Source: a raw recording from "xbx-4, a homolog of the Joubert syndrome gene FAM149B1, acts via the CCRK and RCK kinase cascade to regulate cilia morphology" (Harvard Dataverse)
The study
The authors film GFP-tagged XBX-4 in sensory cilia of live C. elegans, in wild type and in mutants of dyf-18, which encodes the worm's CCRK kinase. The collection holds movies of amphid, phasmid and AWA cilia, with kymographs and particle velocity measurements.

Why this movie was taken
It is one of several recordings of amphid cilia, in the head, of dyf-18 mutants. All recordings were deposited, including those filed as not moving or discarded, so particle movement should not be assumed. Grey is GFP::XBX-4, expressed from the xbx-4 promoter (promoter and tag order inferred from the file name); dendrites and tissue autofluorescence may also appear. Single plane, one channel (488 nm), 333 frames 0.301 s apart, 0 to 99.9 s; full field 512 x 512 px, 0.133 µm per pixel. No stimulus is recorded; age, immobilisation and orientation are unknown. Lightly smoothed, fixed contrast with gamma 0.53, no bleach correction; the brightest spots may clip. The stack was probably motion-aligned, so shifting black edges and whole-image jumps or rotations may be artefacts.

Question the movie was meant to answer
Where is GFP::XBX-4 in the amphid cilia of a dyf-18 mutant, and do any labelled particles move along them, in which direction and how fast?

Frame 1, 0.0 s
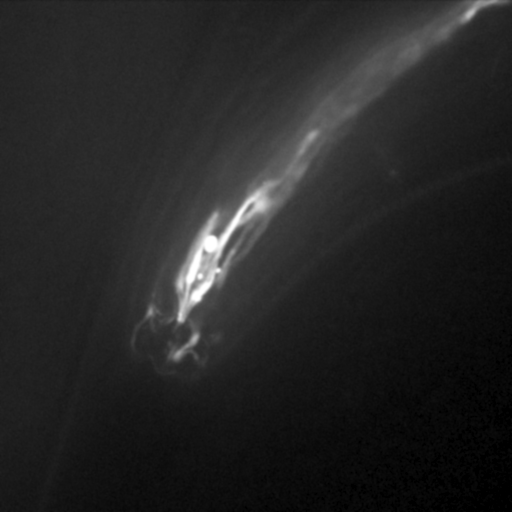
The amphids are the worm's main chemosensory organs. In each, ciliated neurons send dendrites to the nose, and most of their cilia run bundled through a glial channel that opens at a pore. Intraflagellar transport (IFT) maintains these cilia: kinesin-II and OSM-3 carry trains tipward and dynein-2 returns them. In other work, the DYF-18 kinase acts with the MAK-family kinase DYF-5 to control ciliary length, shape and microtubule stability, and their loss alters IFT. XBX-4, the FAM149B1 homolog, has been linked genetically to that pathway. This recording tests where XBX-4 sits without DYF-18 and whether it travels.

Here the dendrites carry diffuse GFP::XBX-4 down to the nose, where the signal is far stronger in several strands that converge on a single point, probably the amphid pore. XBX-4 therefore still accumulates at the ciliated endings, with local thickenings that could be swollen cilia or bases, or overlapping strands. A round body about 2 µm wide, too large for an IFT train, and a few smaller puncta lie among the strands; they may be accumulated protein, swollen membrane or material in glia. The fainter loops at the lips may be autofluorescent cuticle. One frame cannot show motion, and crowding obscures the boundary between dendrite and cilium.

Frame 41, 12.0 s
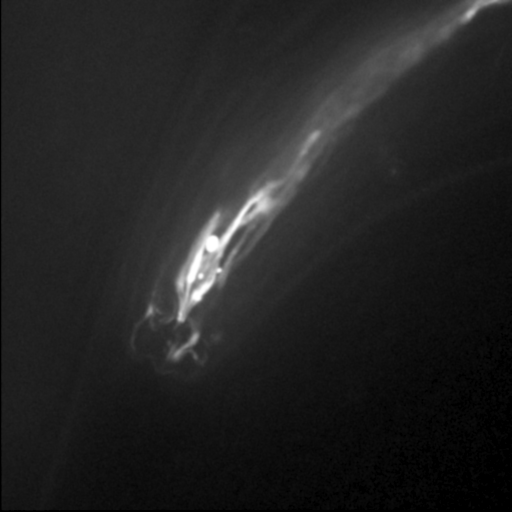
Over these 12 s the dyf-18 mutant's endings hold XBX-4 in a stable layout: the strands, their thickenings and the convergence point keep the same shape. The large round body and the smaller puncta keep their places among the strands to within about 0.1 µm. Around 5 to 8 s the brightest lip structure dims by about a fifth and recovers while a stretch of dendrite brightens, probably because the head tilts slightly through the focal plane. The tips and strands also lose up to a tenth of their signal, as expected from bleaching.

In wild-type cilia, kinesin-driven trains run tipward at about 0.5 to 1.2 µm/s and dynein returns them at 1.1 to 1.35 µm/s (PMC3112216), so a punctum riding steadily would have moved at least 6 µm. These puncta are therefore not in sustained transport, and are more likely anchored or trapped protein, though material in neighbouring glia remains possible.

That does not show that IFT has stopped. Faint trains could be hidden by the bright, overlapping strands, and XBX-4 could be exchanging by diffusion without altering its steady distribution.

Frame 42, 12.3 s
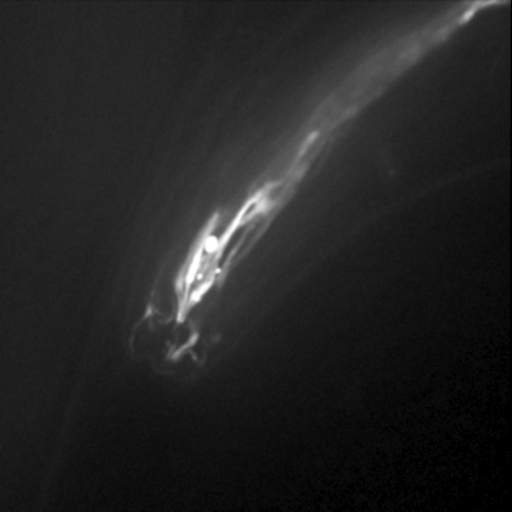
The mutant's ciliary endings did not visibly rearrange in this 0.3 s. The strands, the round body and both small puncta shift together by only about 0.1 to 0.2 µm and keep their spacing. The fainter structures at the lips shift with them, so this is head movement or alignment rather than transport of XBX-4 along the cilia.

This step is short enough to follow a train from one frame to the next, since at typical IFT speeds it would advance only about 0.15 to 0.36 µm. No separate XBX-4 particle can be seen moving relative to its strand, but such a step is close to the optical resolution and to the shared shift. A single pair of frames therefore neither supports nor excludes IFT. The puncta still look anchored, probably as aggregated or trapped protein, while dim trains could remain hidden within the bright strands.

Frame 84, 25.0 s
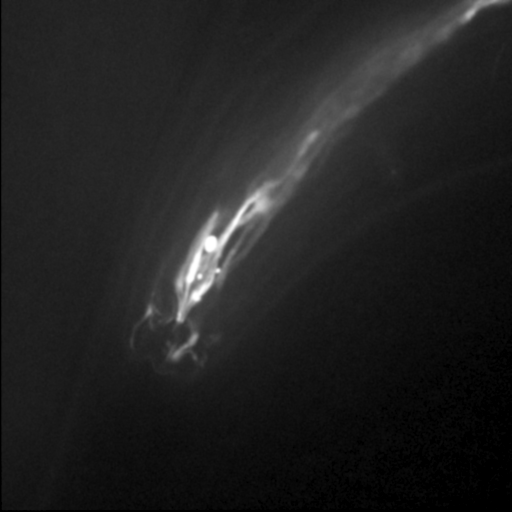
The dyf-18 mutant's endings end these 12.7 s as they began, but the head moves in between. From about 15 to 22 s the outer punctum, a stretch of dendrite and structures at the lips dim and brighten by tens of per cent at different moments, then largely recover by 25 s. Such reversible changes along the whole head fit tissue tilting through the focal plane, not XBX-4 moving between compartments. The round body and two small puncta keep their spacing to within about 0.15 µm.

This persistence strengthens the case that the puncta are held in place rather than just lacking a motor. A free particle of that size would probably have wandered by about half a micrometre or more in this time, so aggregation, tethering or confinement in a small compartment is more likely.

XBX-4 also shows no net build-up towards the tips or the bases. Either its entry and exit balance, or both are slow, and a steady pattern cannot separate these. No sloping track of a moving train appears along the resolved strands, but weak IFT within the brightest, overlapping parts could be missed.

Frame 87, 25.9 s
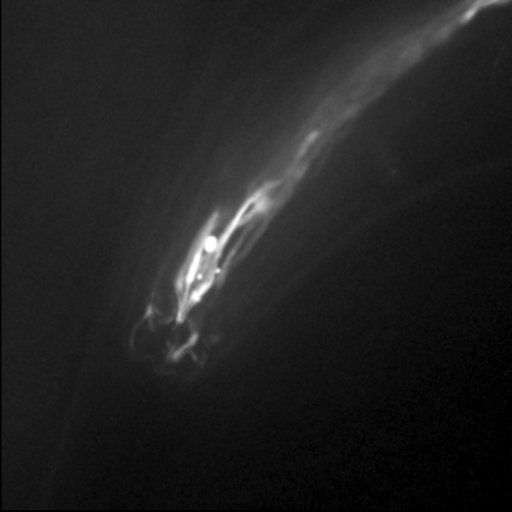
The dyf-18 mutant's endings did not visibly change over these 0.9 s. XBX-4 keeps the same strands and thickenings, and the round body and two small puncta stay within about 0.1 µm of where they were, this time with almost no shared head shift to obscure them.

At typical wild-type IFT speeds, a train would have covered roughly 0.5 to 1.1 µm, enough to resolve an isolated bright particle, and the recording is continuous here. The visible puncta were therefore not being carried at those speeds, which fits anchored or trapped material. No other discrete XBX-4 particle can be followed along a strand in either direction.

This is still weak evidence against transport as a whole: trains may be infrequent, slowed without DYF-18, or carry too little XBX-4 to stand out from the bright, overlapping strands.

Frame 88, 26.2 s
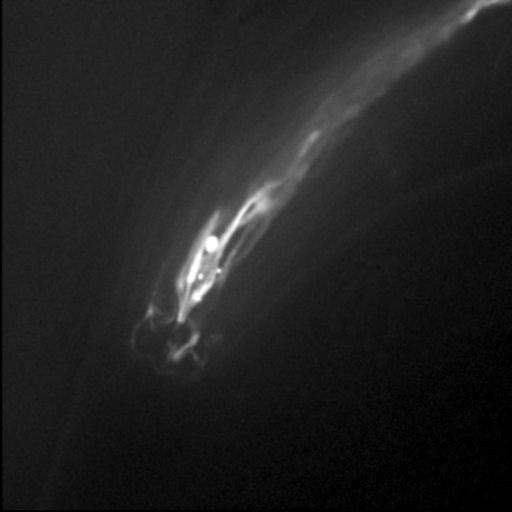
The dyf-18 mutant's endings did not visibly change in this 0.3 s. XBX-4 keeps the same strands, thickenings and convergence point. The round body and both small puncta move sideways by about 0.15 µm together with the strands and the lip structures, keeping their spacing. The field's black edge moves by a similar amount, so this is probably frame alignment, perhaps correcting a slight head movement, and not transport.

A train at wild-type speeds would advance about 0.15 to 0.36 µm in this time, but it would do so along its own cilium and relative to the fixed puncta. No such relative movement of XBX-4 can be made out. The puncta therefore still behave as anchored or trapped material, while one step this short cannot rule out slow or dim IFT within the crowded strands.

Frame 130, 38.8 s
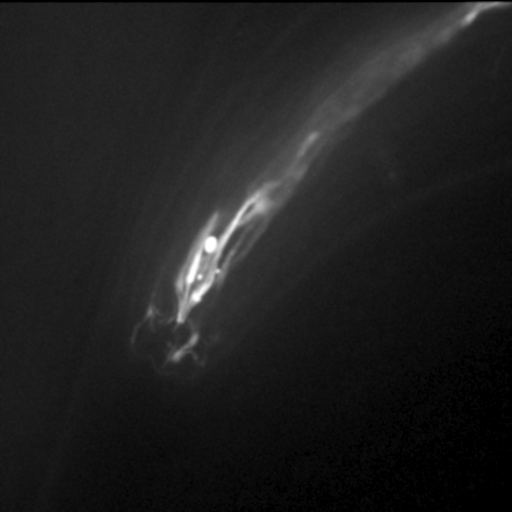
The dyf-18 mutant's endings still hold XBX-4 in the same strands, thickenings and convergence point after another 12.6 s. The round body and both small puncta keep their spacing to within about 0.1 to 0.2 µm, apart from a small shift shared with the lips. Across almost 39 s, any net travel of these bodies relative to the strands is at most a few tenths of a micrometre, roughly a hundredth of a micrometre per second, so even strongly slowed but steady transport is unlikely for them. Anchored or trapped material remains the best reading.

The punctum on the outer side of the bundle dims by about a fifth without moving. Most strands, the tips and the inner punctum also lose roughly 8 to 14% in the same interval, and parts of the lips lose more. Bleaching shared by all of the GFP therefore accounts for much of the loss, and slight defocus probably adds to it at the outer punctum and lips, so this is not good evidence that XBX-4 is leaving. No train can be traced along the resolved strands, while dim IFT in the crowded parts remains possible.

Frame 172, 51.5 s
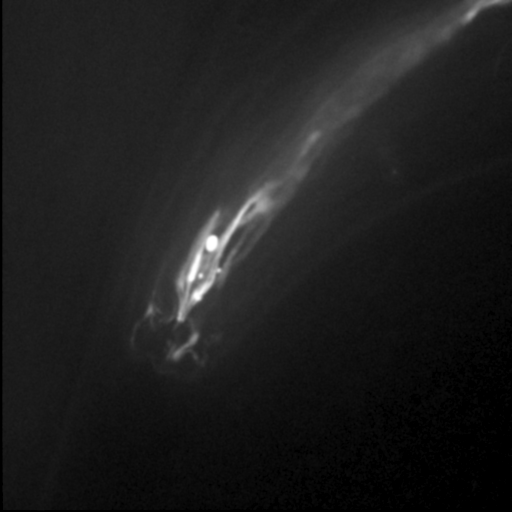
The dyf-18 mutant's ciliary endings did not visibly reorganise over these 12.7 s. XBX-4 keeps the same strands, thickenings and convergence point, and the round body and both small puncta stay in register with them apart from a shared shift of about 0.1 µm. At 39 to 43 s the thickening just behind the convergence point dims by about a tenth while the outer punctum brightens by a similar fraction, and both changes then reverse. Opposite, reversible changes in structures several micrometres apart fit a tilt through the focal plane. Beneath them the outer punctum and the strands keep fading at a similar pace, which fits bleaching better than selective XBX-4 loss.

The steady pattern now spans 51.5 s. Wild-type amphid channel cilia are several micrometres long, and ADL's reach about 10 µm (PMC3965213), so an IFT train would cross one in about 5 to 20 s, and more than one crossing would fit in this time. If XBX-4 were delivered rapidly to the tips but not returned, the tips would probably brighten relative to the rest, and they do not. Balanced traffic, slow exchange or a largely immobile pool would all fit. Dim trains within the overlapping strands cannot be excluded.

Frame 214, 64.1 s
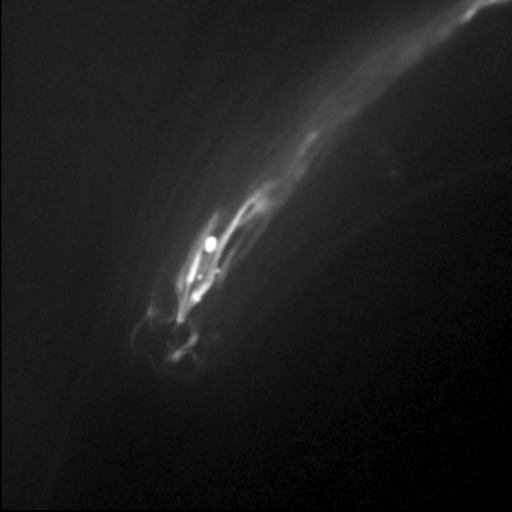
The dyf-18 mutant's endings did not visibly change over these 12.6 s beyond the shared fading. XBX-4 keeps the same strands and thickenings, and the round body and both small puncta stay in register with them. The shared shift of about 0.1 µm matches the field edge, so it is probably frame alignment.

Position only partly narrows what these bodies could be. The round body lies about 11 µm behind the convergence point and the puncta about 7 and 9 µm. If that point is the pore, wild-type channel cilia could reach the puncta, since ADF and ADL cilia are about 8 and 10 µm long (PMC3965213), and the round body would lie near the ciliary bases or in the distal dendrites. In other work, loss of DYF-18 or DYF-5 lengthens rod-like cilia (PMC9391949), so all three bodies could also be inside cilia, or in the sheath glia that wrap the bases.

Farther back, a short XBX-4-rich stretch of dendrite also stays put, with no discrete packet seen leaving it. Dim IFT in the crowded strands remains possible.

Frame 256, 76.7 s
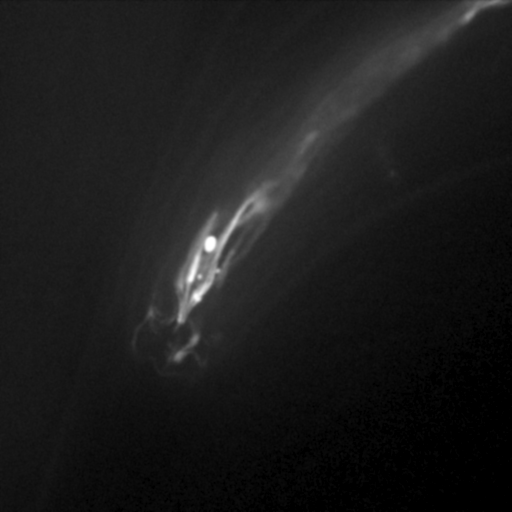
The dyf-18 mutant's endings still did not reorganise over these 12.6 s, although the head tilts again. From about 66 to 72 s the thickening behind the convergence point dims by about a tenth while the outer punctum brightens, and both then reverse. The lips also end about 0.2 µm out of step with the bundle. The round body and both small puncta nevertheless hold their spacing to within about 0.1 to 0.2 µm, so over nearly 77 s none has been carried along a cilium.

The short XBX-4-rich stretch of dendrite fades but stays in place, and the strands, tips and lips fade with it. Bleaching plus changing focus therefore explains this better than XBX-4 moving forward from the dendrite, especially as neither the strands nor the tips show a net gain.

A fixed position does not mean that the molecules inside are fixed: XBX-4 could exchange between the puncta and their surroundings. The centre of the round body is clipped, but its edge and clipped area have been shrinking, so it too is losing signal. Photobleaching one body and watching for recovery would test exchange; dim IFT in the crowded strands remains unresolved.

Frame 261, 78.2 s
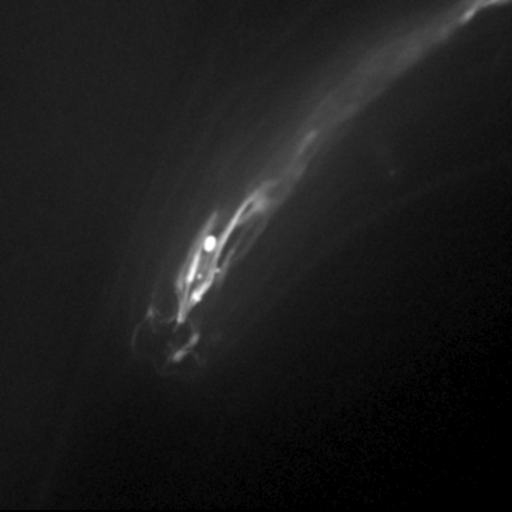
The dyf-18 mutant's endings did not visibly change over these 1.5 s, apart from a shared shift of about 0.1 µm. XBX-4 keeps the same strands and thickenings, and the round body and both small puncta stay in register with them.

A train at wild-type IFT speeds would have advanced about 0.75 to 1.8 µm, well beyond that shift. The most informative places are the fainter outer strands and the separated strand behind the round body, where less overlapping signal should hide a train. No discrete XBX-4 particle can be followed along them in either direction, although they may be distal dendrite rather than cilium.

The continuous record of brightness along each strand up to now also shows no sloping track, only stationary bands and brief changes shared along a strand. A compact train adding about a tenth to the local brightness would stand out there. So any XBX-4 moving on these strands is probably sparser, dimmer or slower than that, or spreads by diffusion, and the brightest, clipped stretches near the convergence point remain blind.

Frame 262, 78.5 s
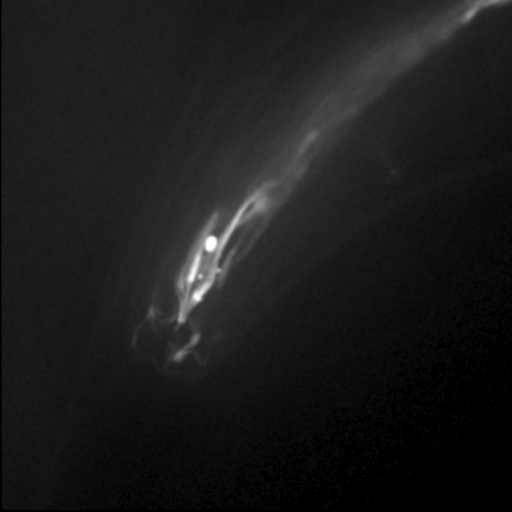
The dyf-18 mutant's endings did not visibly change in this 0.3 s. XBX-4 keeps the same strands, thickenings and convergence point. The round body and both small puncta move sideways by about 0.1 µm together with the strands and the lip structures, keeping their spacing, and a black strip of similar width opens at the field edge, so this is probably frame alignment.

A train at wild-type IFT speeds would have advanced only about 0.15 to 0.36 µm, comparable to or slightly more than the shared shift, and no XBX-4 particle can be seen slipping along its strand relative to the puncta. This step agrees with anchored or trapped material in the puncta, but adds little about dim or slowed IFT within the bundle.

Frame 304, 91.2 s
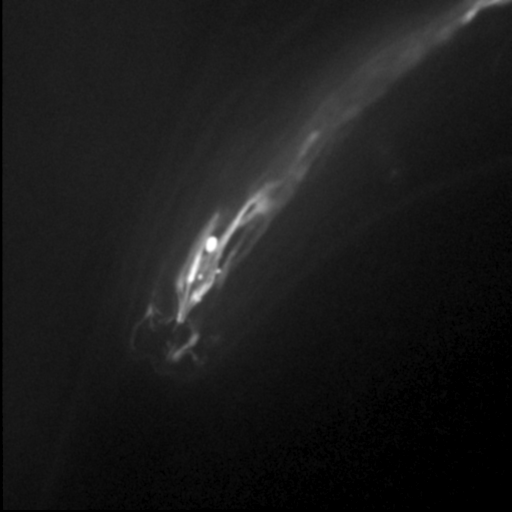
The dyf-18 mutant's endings keep the same XBX-4 strands and convergence point over these 12.7 s, but the tissue shifts abruptly near 87 s. Within about a second the thickening just behind the convergence point loses roughly 15% of its signal, while the bright strand beside it, both puncta, a strand behind the round body and the lips brighten by about a tenth or more. It stays dim to 91 s, ending about a quarter below its level at the start of the interval.

XBX-4 could not plausibly spread from one thickening to structures many micrometres away in so short a time, and no particle is seen leaving it. The lips had meanwhile shifted by about 0.2 µm relative to the bundle, and the dendritic haze resolves into finer strands. A slight head tilt or change of focal plane is therefore the more likely cause, as in the brief, reversible dips of the same thickening near 40 and 70 s.

That also weakens brightness here as a measure of XBX-4 turnover, since a thickening or overlap can dim simply by leaving focus. The round body and both small puncta hold their spacing to within about 0.1 to 0.2 µm, so over 91 s none has been carried along a cilium. Dim IFT in the crowded bundle remains unresolved.

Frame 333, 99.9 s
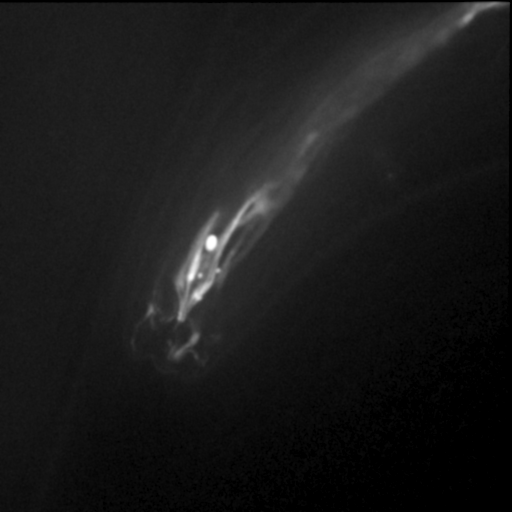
The dyf-18 mutant's endings did not visibly reorganise over these last 8.7 s. XBX-4 keeps the same strands and convergence point, and the round body and both small puncta stay in register with them after a shared shift of about 0.1 µm. From about 95 s the bright strand, the tips, both puncta and the dendritic stretch dim, while the thickening behind the convergence point and one lip structure brighten in the last two seconds. These mixed changes again fit a shift in focal plane rather than XBX-4 leaving the cilia.

Over the full 100 s the strands and puncta lose from about a third to half of their signal, as does the surrounding tissue, which fits bleaching. XBX-4 still remains concentrated at the ciliated endings, so DYF-18 is not strictly needed for it to accumulate there, although its exact place within each cilium is unresolved. None of the discrete bodies travels, and no moving track appears along the resolved strands, which gives no transport speed or direction. The bodies fit aggregated, tethered or trapped protein. Diffusive exchange and IFT that is dim or hidden in the brightest parts of the bundle remain possible, and one animal cannot show that losing DYF-18 causes the immobility.

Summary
Amphid neurons send dendrites to the nose, where their cilia sense chemicals near a pore. In other work, kinesin-II and OSM-3 carry IFT trains tipward and dynein-2 returns them, while the DYF-18 and DYF-5 kinases restrict ciliary length (PMC9391949). XBX-4 is linked genetically to this kinase pathway.

In this dyf-18 mutant, XBX-4 is diffuse in the dendrites and concentrated in strands converging on the probable pore. That pattern is present at 0 s and persists at 25.0, 51.5, 78.2 and 99.9 s. A round body about 2 µm wide and two small puncta keep their spacing to within 0.1 to 0.2 µm throughout.

The strands and puncta lose from about a third to half of their signal, much like the surrounding tissue, which fits bleaching. The head also tilts or changes focus several times, near 18, 40, 70 and 87 s. In the last three, a thickening near the pore dims while the outer punctum brightens; at 87 s this takes about a second, the neighbouring strand brightens too, and the thickening has not recovered by 99.9 s. No particle leaves it. The steady pattern could reflect balanced exchange or a largely immobile pool.

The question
The movie answers this partly. XBX-4 is enriched in the ciliated endings throughout (0.0 to 99.9 s), so it can accumulate there without DYF-18, but crowding hides the boundary between dendrite, ciliary base and shaft. Two wild-type and two other dyf-18 recordings also show XBX-4 concentrated at the nose.

No labelled particle was seen travelling, so there is no direction or speed to report. The round body and puncta keep their places over 100 s, which excludes sustained transport of those bodies. Kymographs along the resolved strands show no sloping tracks and no consistent tipward or baseward bias. Simulated trains at 0.7 µm/s adding a tenth to the local brightness show up individually in the same analysis, so brighter trains should not have been missed on those strands. Dimmer or slower trains, or any in the clipped and overlapping stretches, remain possible.

The wild-type comparison is not decisive. One wild-type recording gives a faint tipward bias on a single strand, sensitive to how the analysis is done, and the other shows no clear tracks. Immobility here therefore cannot be attributed to the mutation without more animals.

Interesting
1. The round body stays brightest, but its edge dims and its clipped core shrinks to about a third of its area, so it fades too. It could be an XBX-4 aggregate, a membrane swelling or material taken up by glia; in other work, sheath glia engulf vesicles shed at ciliary bases (PMC8492061). No comparable body stands out in two other dyf-18 recordings, so it is probably not a constant feature of the mutant. I am confident that it is stationary, but not of its identity. Membrane and glial markers would place it, and photobleaching it would test exchange.

2. Strong XBX-4 signal extends about 20 µm behind the convergence point, beyond the 8 to 10 µm of wild-type ADF and ADL channel cilia (PMC3965213). The cilia could be long, as expected without DYF-18, or XBX-4 could fill the distal dendrites. One wild-type recording confines the brightest signal to about 10 µm and another extends it much farther, so this is not clearly a mutant trait. Transition-zone and ciliary tubulin markers would distinguish these.

3. Fine structures at the lips persist throughout, and similar short ones appear in the other recordings of both genotypes, so they are not specific to the mutant. They could be autofluorescent cuticle or XBX-4 in the cilia of other sensory neurons. They fade by about half, like the strands, but so does the background, so fading does not decide it. My confidence in either is low. Imaging unlabelled worms and adding markers for labial or cephalic neurons would tell.

